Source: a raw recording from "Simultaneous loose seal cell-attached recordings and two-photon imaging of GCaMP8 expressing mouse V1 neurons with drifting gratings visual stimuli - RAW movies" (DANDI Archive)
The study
The authors expressed GCaMP calcium sensors by AAV (synapsin promoter) in layer 2/3 of mouse primary visual cortex and combined two-photon imaging with a loose-seal pipette recording of one neuron, to test how fluorescence reports action potentials.

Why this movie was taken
It is one of many recordings made to compare sensors; it was not chosen for what it shows. Male mouse 472179, lightly anaesthetised, about 101 µm deep; jGCaMP8m brightens as calcium rises. Top panel: fluorescence, fixed contrast. Bottom panel: dF/F of the same field against each pixel's 25th percentile in this clip, -14.4% (black) to +66.9% (white). The recorded neuron, putatively pyramidal, is about 77% from the left and 60% from the top of each panel. Pixels 0.42 µm. Acquired at 122 Hz, 20 raw frames averaged per frame (about 0.16 s), so fast kinetics are blurred; lightly smoothed, with no motion or bleaching correction. Clip 0-32.8 s, an excerpt. Full-field gratings (0.05 cycles/degree, 1 Hz) to the opposite eye: 45° 1.8-3.8 s, 315° 5.8-7.8, 360° 9.8-11.8, 270° 13.8-15.8, 360° 17.8-19.8, 315° 21.8-23.8, 135° 25.8-27.8 and 29.8-31.8 s. The view may be rotated or mirrored.

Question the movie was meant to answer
Does fluorescence in the recorded neuron, other cell bodies or neuropil change over time, and how does any change relate to the gratings and the recorded neuron's action potentials?

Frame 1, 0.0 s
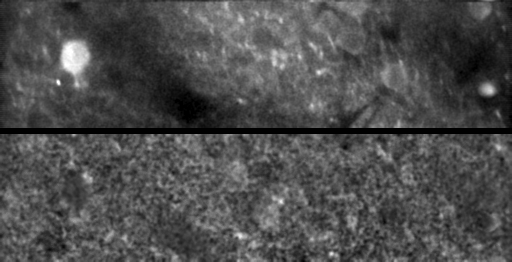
Layer 2/3 neurons of visual cortex sit here in a dense felt of axons, dendrites and synapses, and their calcium is read out by jGCaMP8m. When a neuron spikes, voltage-gated channels admit calcium, the sensor binds it and brightens, and pumps and buffers then restore rest. Neuropil signal pools calcium in many processes, both pre- and postsynaptic. The gratings will ask which cells and processes prefer which orientation or direction, while the pipette, probably the straight-edged shape reaching toward the recorded neuron from below, detects that cell's spikes.

No grating is on, but the network is not at rest. Neuropil stands about 12% above its baseline, and two dim central cell bodies stand about twice as high. Gratings come every 4 s, so one probably ended about 0.2 s before this excerpt, making this the likely tail of a visual response; spontaneous activity could look the same. The recorded neuron, a dim rounded soma, is raised less than its surroundings, so there is no sign of a recent burst, though a single spike could be lost. The very bright soma with a stubby process is only about 6% up, so its brightness more likely reflects heavy sensor expression or high resting calcium than a current transient. Dark swaths are probably blood vessels or their shadows.

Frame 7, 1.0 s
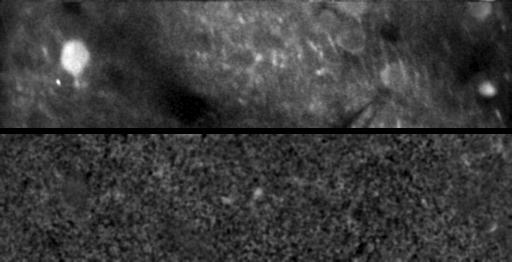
The neuropil finishes clearing calcium left from before the clip, and then small processes fire on their own, all before the clip's first grating. Its elevation falls from about 13% to 2% within 0.3 s, while the brightest soma and the vessel shadow had little of it to lose. This favours clearance of calcium from many processes over a change in illumination. The likeliest source is the response to a grating that, on the 4 s schedule, ended just before the clip, though a spontaneous burst of shared activity is not excluded.

At about 0.5 s a thin process with a swollen end, beside the small bright soma, lights up within one averaged frame. It is fading by 0.7 s and nearly gone by 0.8 s. The adjacent soma shows no matching rise, only a thin crescent at its edge that looks like motion, so the source is probably an axon with a bouton or a dendrite of another cell. By 1.0 s two puncta brighten in the central neuropil, perhaps boutons or spines. The recorded neuron stays flat, and the pipette logs no spikes.

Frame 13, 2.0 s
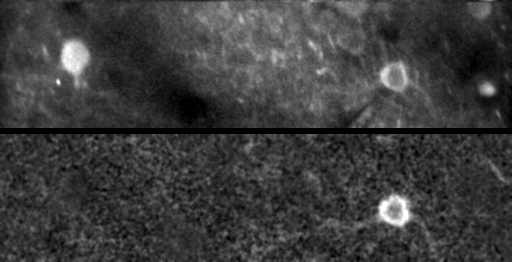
The recorded neuron fires a burst at the start of the 45° grating. The pipette logs seven spikes between about 1.7 and 2.0 s, the first at or just before the 1.8 s onset. The soma is still almost flat in dF/F at 1.8 s, then by 2.0 s lights up as a bright ring, about 59% at the rim and half that over the centre. jGCaMP8m is largely excluded from the nucleus, so the ring is the cytoplasm filling with calcium. A faint process leaves the soma on the side away from the pipette, and a fainter streak lies on the opposite side. These are probably its dendrites, invaded by backpropagating spikes. Most of the burst suits a visual response, but the earliest spike means background activity may have contributed.

Before the grating, small processes fire independently: several flash between 1.3 and 1.5 s, mostly fading by 1.6 s. A soma-sized central patch, probably a dim or slightly out-of-focus cell body, was already rising at 1.6 s, so the grating cannot have started it. It peaks near 18% at 1.8 s, when a structure at the field's edge also flashes, and both decline by 2.0 s. The brightest soma stays flat, so this is not a field-wide shift.

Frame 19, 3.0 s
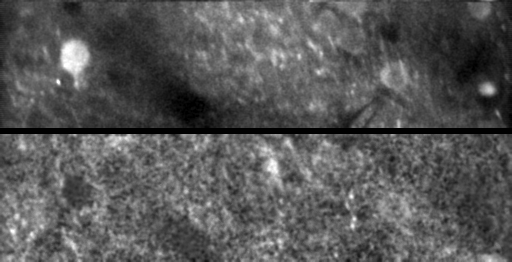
The recorded neuron clears its calcium quickly while the surrounding network becomes active. Its ring dims markedly by 2.1 s and is only a faint patch by 2.3 s, the rim losing its lead over the centre. Pumps, buffers and jGCaMP8m's fast unbinding make such a drop plausible, and it matches a brief discharge rather than sustained firing. A second rise comes at 3.0 s, to about 29% at the rim against 19% in the surrounding neuropil, just after the pipette logs two spikes at 2.9 s. This is about one 1 Hz grating cycle after the first burst, so the cell may follow the stimulus phase, weakly.

From 2.3 s the neuropil brightens broadly and stays raised, while the brightest soma and the vessel shadow remain dark, which argues against an illumination change. This probably reflects many axons and dendrites driven by the grating. A central process stays bright from 2.3 s, and beads beside the recorded neuron, probably boutons on one axon, light up repeatedly. A dim neighbouring soma brightens at 2.6 s and fades by 2.8 s, perhaps a brief spiking response.

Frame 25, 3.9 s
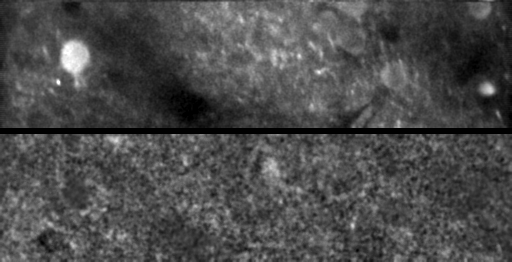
The surrounding network stays active through the rest of the grating, then starts to quieten as it ends. Neuropil dF/F remains raised until about 3.8 s and is clearly lower at 3.9 s, while the brightest soma, which barely joined the rise, stands out less against it. Withdrawal of visual drive, with calcium clearance outpacing new influx, would explain this, though one trial cannot exclude a chance decline in shared activity.

The central process holds its signal to 3.8 s and weakens at 3.9 s, suggesting repeated firing or sustained synaptic input rather than one spike. The beads beside the recorded neuron fade early, leaving one faint spot. A dim soma among the upper neighbours is raised at 3.4–3.6 s and falls by 3.8 s, possibly a brief spiking response.

The recorded neuron clears the calcium from its two spikes by 3.3 s, when its soma is already below the surrounding neuropil. The pipette logs no more spikes and no ring returns. Any following of the 1 Hz grating is therefore weak here: a burst in the first cycle, two spikes in the second.

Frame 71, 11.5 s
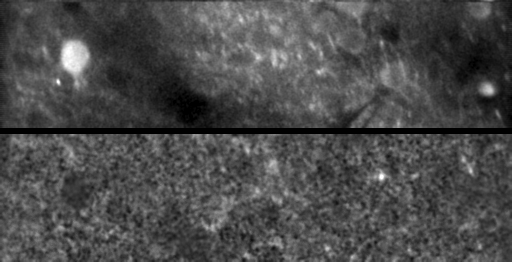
The recorded neuron answers each new grating briefly and stays nearly silent while the grating drifts on. Two spikes at 5.9 s, just after the 315° onset, lift its soma to about 19% at 6.1 s. Six at 9.9 s turn its cytoplasm into an intense ring at 10.0 s, when two dim central somata also brighten. That ring has sunk into the neuropil by 10.5 s, and a single spike at 11.2 s adds only about 6%. Three spikes at 8.4 s give a weaker ring 0.7 s after the 315° grating ended, either spontaneous or an offset response.

The neuropil follows the gratings only loosely. It is already creeping up before 315°, stays raised to 7.9 s, falls below baseline by 8.4 s and is lowest near 9 s. Its next rise has begun by 9.7 s, slightly before the 360° onset, so ongoing network activity contributes. Individual processes differ: short processes flash at 4.6–4.8 s with the screen blank, a curved fibre, probably a dendrite, lights at 7.2–7.4 s late in the 315° grating, and a spot near the upper neighbours stays bright from 10.8 to 11.5 s, probably a bouton or spine.

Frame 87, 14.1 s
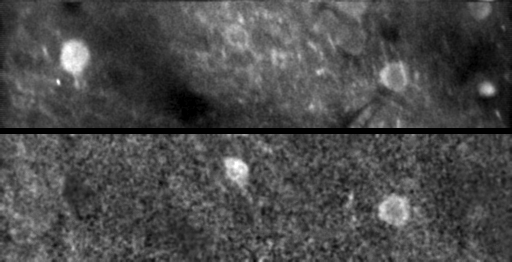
The recorded neuron discharges again at a grating onset, with a central neighbour close behind. The pipette logs five spikes at 13.9–14.1 s, and the ring of cytoplasm around the dimmer nucleus is visible by 13.9 s, within about 0.15 s of the 270° onset, and stronger at 14.1 s. The neighbour is barely raised at 13.9 s, then at 14.1 s shows its own ring and a tapering process, probably a dendrite loaded by backpropagating spikes. Shared input could recruit both. The recorded neuron has now fired at the onset of 45°, 315°, 360° and 270°, so it looks broadly responsive to onset, though single trials do not measure tuning. It also fired one spike at 13.4 s, a faint 8% rise in an otherwise silent field.

The neuropil dips as the 360° grating ends, surges again to about 17% at 12.1 s, falls by 12.8 s and is below baseline at 13.3–13.8 s before rebounding. The brightest soma changes far less. The surge may be an offset response or ongoing shared activity, and the trough may be a network silence of the kind known under anaesthesia. A central process flashes at 12.1–12.3 s, while a neighbouring patch stays active to about 13.0 s.

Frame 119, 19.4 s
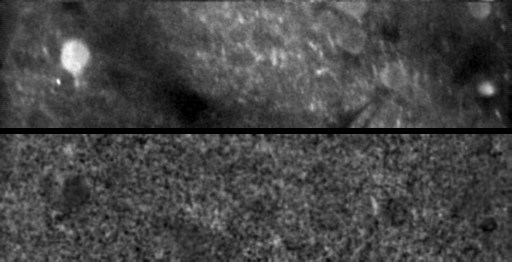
Two central neurons respond strongly to the 270° grating, then the network falls into near-silence. The first neighbour peaks at about 14.3 s and a second soma, some 25 µm away, at 14.4–14.6 s. Each rises again one grating cycle later, at 15.3 and 15.6 s, strongly in the first and more weakly in the second. Their calcium therefore probably follows the 1 Hz grating, each at its own phase, whereas the recorded neuron's ring fades and the pipette logs no later spikes in this grating.

Neuropil dF/F is still raised at 15.9 s, drops by 16.1–16.4 s, and is lowest from 17.4 to 17.9 s. The brightest soma and vessel shadow change less, so many axons and dendrites probably lost calcium together. With the 360° grating it recovers slowly, from 18.0 s to about 10% at 19 s. A similar trough preceded 270°, so visual drive may re-ignite an anaesthetised lull.

The recorded neuron fires two spikes at 17.9 s and shows a weak ring at 18.0 s, much less than in the first 360° trial, so its response varies. An upper neighbouring soma brightens briefly at 18.5 s, and a streak beside the recorded soma at 19.2–19.4 s suggests local process activity.

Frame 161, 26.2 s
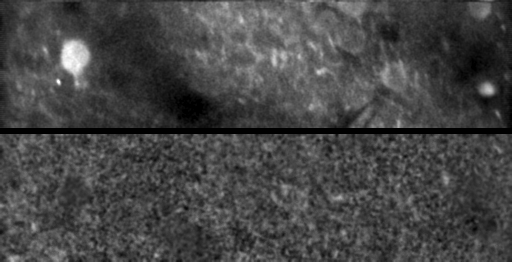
The recorded neuron keeps marking grating onsets while the network cycles through drive, silence and re-ignition. Four spikes at 21.9–22.0 s, as 315° begins, fill its cytoplasm as a ring at 22.0 s, and three at 25.9 s give a weaker ring at 25.9–26.1 s as 135° begins. A dim central soma brightens with it at 26.1 s, the cell that also accompanied its burst in the first 360° trial, so shared input is likely.

Neuropil calcium surges after the 360° grating ends, at 20.0–20.5 s, then collapses. It rises again from 22.0 s with the 315° grating, is still raised at 24.3 s, after offset, collapses by 24.8 s and is below baseline to 25.9 s. It rises within 0.3 s of the 135° onset. The brightest soma changes far less. This again looks like shared synaptic activity switching off and being restarted by visual input, though a coincident spontaneous recovery remains possible.

Within the active phase, different processes take turns. The curved fibre seen late in the first 315° grating, probably a dendrite, lights again at 23.1–23.8 s. At 24.3 s scattered short processes light up together, including the streak beside the recorded soma, and another is faintly active at 26.2 s, favouring recurrent activity over motion.

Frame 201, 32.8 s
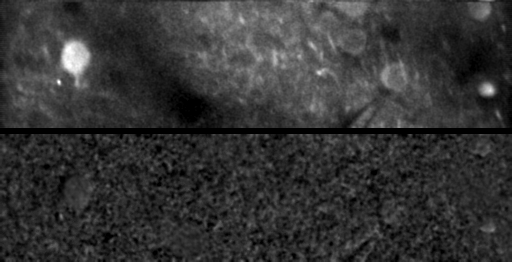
The recorded neuron gives its strongest response, then fires again one grating cycle later. The pipette logs 11 spikes at 29.9–30.3 s as the second 135° grating begins. The soma exceeds the display ceiling from 30.0 to 30.3 s, its dendrites show, and the same dim central soma brightens with it at 30.0 s. Its signal nears the neuropil level by 30.8 s, and four more spikes at 31.1–31.3 s raise a weaker ring that fades by 31.8 s. The first 135° trial drew only three spikes, so its response strength varies. This pair, about one 1 Hz cycle apart, again suggests phase-following.

With the screen blank it also fires two spikes at 28.5 s and three at 29.5 s, each with a weak ring. At 28.5 s the brightest soma lights up too, about 13% at its rim and stubby process, and fades by 28.9 s: a real calcium transient in a cell that had hardly changed.

The neuropil stays high through the first 135° grating, is silent from 28.9 to 29.8 s, reactivates by 30.2 s and fades to near baseline by 32.8 s. One short process is strongly raised through both 135° gratings, about 45–50% then 35–40%, and dark between them, suggesting a tuned bouton or dendrite.

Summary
Visual input drives axons, dendrites and somata in this layer 2/3 network. Spikes and synaptic input admit calcium, jGCaMP8m reports it, and pumps and buffers clear it within a fraction of a second. Neuropil is raised in all eight gratings. In six it starts about 0.1–0.3 s after onset; before the first 315° and first 360° gratings it was already rising. Several epochs outlast the stimulus, with a second surge 0.2–1 s after offset (4.7, 12.1, 20.0–20.5, 24.1–24.3 s). Lulls separate most of them (about 8.2–9.5, 13.1–13.8, 16.2–17.9, 21.3–21.8, 24.8–25.9 and 28.4–29.8 s). The raised signal at 0 s is probably the tail of a grating just before the clip.

The recorded neuron fired at every grating onset, with 7, 2, 6, 5, 2, 4, 3 and 11 spikes in order, and its cytoplasm brightened each time. Later cycles drew few spikes (2.9, 11.2, 31.1–31.3 s). It also fired with the screen blank at 8.4, 13.4, 28.5 and 29.5 s. Two central neighbours responded to 270° and rose again a cycle later, and another brightened with the recorded neuron at 10.0, 26.1 and 30.0 s.

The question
Answered for this cell. Fluorescence changes in all three compartments. All 15 logged groups of spikes coincide with a somatic rise within about one averaged frame, and the rise grows with spike number (r = 0.96): roughly 6–8% for one spike, about 66% for eleven. Single spikes are barely above noise and could not be told from neuropil without the pipette, as known for GCaMP6 in population imaging (PMC8060029). Of 56 spikes, 40 cluster around grating onsets, 7 come later in a grating and 9 with no grating. Repeats differ as much as directions do (360°: 6 and 2; 135°: 3 and 11), so one or two trials cannot define tuning. Neuropil rises in every grating and lasts longer than the spiking; in other work too it is more reliable than neighbouring somata (PMC5519560).

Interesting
1. Some processes repeat their response by orientation. One short process is strongly raised in both 135° and both 315° trials, which share an orientation, and little in the others; a curved dendrite lights most in both 315° trials. The field's response pattern is also more alike between trials of the same orientation (mean correlation 0.80 against 0.70). A central process bright in 45° and the first 360° did not respond to the second 360°, so not every such patch is reliably tuned. Moderate confidence; test with many randomised trials and sparse labelling.

2. Network silence follows several gratings, often after a brief offset surge, and the next grating usually ends it. Visual stimuli can evoke cortical bursts in anaesthetised mouse visual cortex (PMC3504086), so this could be a down state that input interrupts, or post-stimulus suppression. Moderate confidence that activity falls, low on cause, since stimuli are evenly spaced. Test with irregular intervals, blank trials, local field potential and awake recording.

3. The brightest soma looks filled, without the dark nucleus of the recorded neuron, and mostly follows the neuropil only weakly. Yet at 28.5 s its rim and process rose about 13% as the recorded neuron fired two spikes in a silent field, and it rose about 10% at 30.2 s. It is therefore alive and active, perhaps with responses blunted by sensor overload; nucleus-filled GCaMP neurons respond less in other work (PMC9699699). A different cell type with high resting calcium is also possible. Low to moderate confidence; test with nuclear and interneuron markers, a calcium-insensitive reference, and targeted recording of its spikes.

